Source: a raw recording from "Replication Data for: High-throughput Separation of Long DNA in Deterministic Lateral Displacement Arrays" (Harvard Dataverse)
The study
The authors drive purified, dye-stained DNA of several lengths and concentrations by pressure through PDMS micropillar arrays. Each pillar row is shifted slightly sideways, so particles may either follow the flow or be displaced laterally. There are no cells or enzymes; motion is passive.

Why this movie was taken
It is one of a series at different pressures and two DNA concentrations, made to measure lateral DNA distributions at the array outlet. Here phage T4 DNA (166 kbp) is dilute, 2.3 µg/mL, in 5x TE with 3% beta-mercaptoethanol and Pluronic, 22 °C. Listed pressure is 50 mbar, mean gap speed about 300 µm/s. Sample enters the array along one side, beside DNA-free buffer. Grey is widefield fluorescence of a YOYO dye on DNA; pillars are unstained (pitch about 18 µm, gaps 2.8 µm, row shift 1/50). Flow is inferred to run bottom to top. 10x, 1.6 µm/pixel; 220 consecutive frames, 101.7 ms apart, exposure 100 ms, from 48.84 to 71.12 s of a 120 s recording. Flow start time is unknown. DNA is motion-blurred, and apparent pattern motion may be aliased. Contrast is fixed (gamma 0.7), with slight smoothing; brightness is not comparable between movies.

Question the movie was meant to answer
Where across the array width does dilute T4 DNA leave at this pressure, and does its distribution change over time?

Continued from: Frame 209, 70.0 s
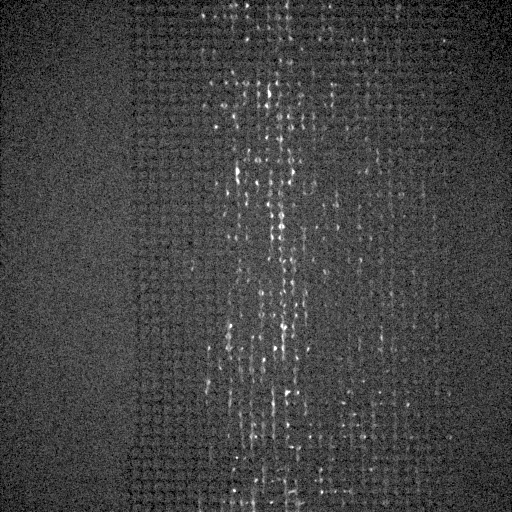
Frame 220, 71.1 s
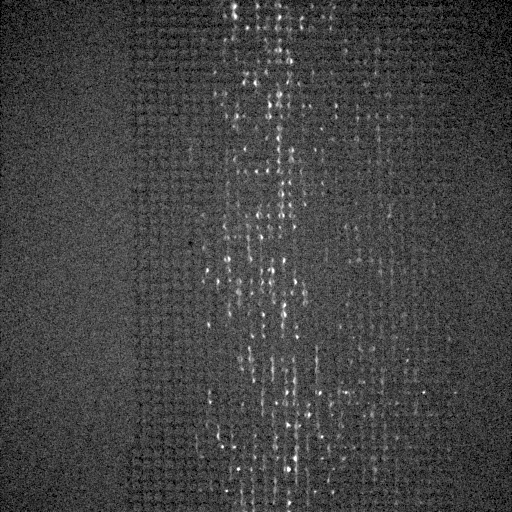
The T4 DNA still flows to the end of the movie at unequal speeds, and its lateral distribution holds. The bright clump on the band's edge-facing side advances about 14 rows in 1.1 s (near 230 µm/s) and reaches the outlet end of the view, still in its lane. Followed since about 67 s, it has passed some 44 rows without a visible lane change. That is short of the roughly 50 rows between zigzag steps, and it entered the view within the stretch where other DNA crosses, so it does not by itself favour bumping.

In the busiest lanes, two clusters each gain about 11 rows (near 180 µm/s). A pair just beyond the far border makes only about six (near 100 µm/s). Farther upstream, sideways pieces in and beyond the band pause between pillars and pass on into the next lane, as they have throughout.

Over 22 s, successive molecules fill the same interior band with a sparse far-side population, although many cross one lane away from the visible edge on the way. Such steps offset the columns' lean toward that edge, so DNA can change lanes while the band stays put in the channel. Supply fluctuates along the flow, but no sustained lateral drift is evident.

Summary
Dilute T4 DNA, a soft coil about as wide as the gaps, is carried passively through the pillar array. From 48.8 to 71.1 s, molecules fill a broad interior band with a sparser, fainter population beyond it and nearly empty lanes beside the near array edge. Tracks away from the upstream end move at a median of about 135 µm/s, mostly 100–190; single groups range from near 30 (61.7 s) to 230 µm/s (70.0–71.1 s). Neighbours therefore separate or catch up along the flow: a file about 230 µm long at 57.7 s must hold several molecules. Much DNA also changes lanes. Toward the upstream end, pieces lying sideways between two pillars creep a few micrometres per second into the next lane; one took about 2.5 s (51–53.5 s). Of 288 such events resolved in the upstream third of the view, 274 went away from the near edge, the zigzag direction. One bright group kept its lane for 44 rows, less than one zigzag period. At 62.0–62.5 s one piece hooked around a pillar and slipped off. Roughly three field transits had replaced most molecules by 66.5 s, yet the borders held. Stretching and recoil are plausible, but blur and overlapping molecules leave them unproven.

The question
Mostly answered for this window. DNA approaches the outlet in an interior band: half of its fluctuating signal lies within about 230 µm of the near edge, and 80% between about 155 and 330 µm, in an array about 520 µm wide. It is busiest near 220–260 µm, with a second peak near 165 µm; faint DNA extends almost to the opposite edge. In five successive windows these positions vary by less than about 10 µm, so no sustained lateral change is evident over 22 s. Changes outside this window cannot be excluded. On transport mode, the directed lane crossings show that at least a substantial minority zigzags: about 10–30 were resolved across each lane boundary, against roughly 40–50 molecules passing along each lane. Faint or overlapping crossings are missed, so the true share, and whether any DNA is bumped throughout, remain open. No reference particle is shown. In the companion movies at the same concentration, the midpoint lies near 240 µm at 100 mbar and 290 µm at 500 mbar, so DNA leaves farther from the near edge at higher pressure.

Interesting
1. Lane crossings cluster in the upstream 16 rows and begin again weakly at the top of the view. The side walls step by one pitch at the middle of the main cluster, so the array's 50-row repeat may concentrate cross-flow there; that cause is a guess. Speeds differ most in this region and converge downstream, and DNA nearer a pillar wall is somewhat slower, so position within a lane probably explains part of the unequal pace. Tracer beads imaged over several repeats would test it.

2. DNA bunches into long files (57.7 s) and nearly level fronts across lanes (63.7 s), and spots line up along one row at 60.2 s. This could be chance, uneven supply or molecules influencing each other. Confidence is low. Comparing spatial correlations with random arrivals, then diluting further, would test it.

3. Bumping would push DNA toward the near edge, so the sample probably entered on the far side, and the faint far-side population has been displaced least. It could be shorter fragments, softer or more stretched molecules, or inlet spreading; uneven illumination may also lower its brightness. Collecting it separately for pulsed-field gel sizing, and tracking molecules over several hundred rows, would distinguish these.

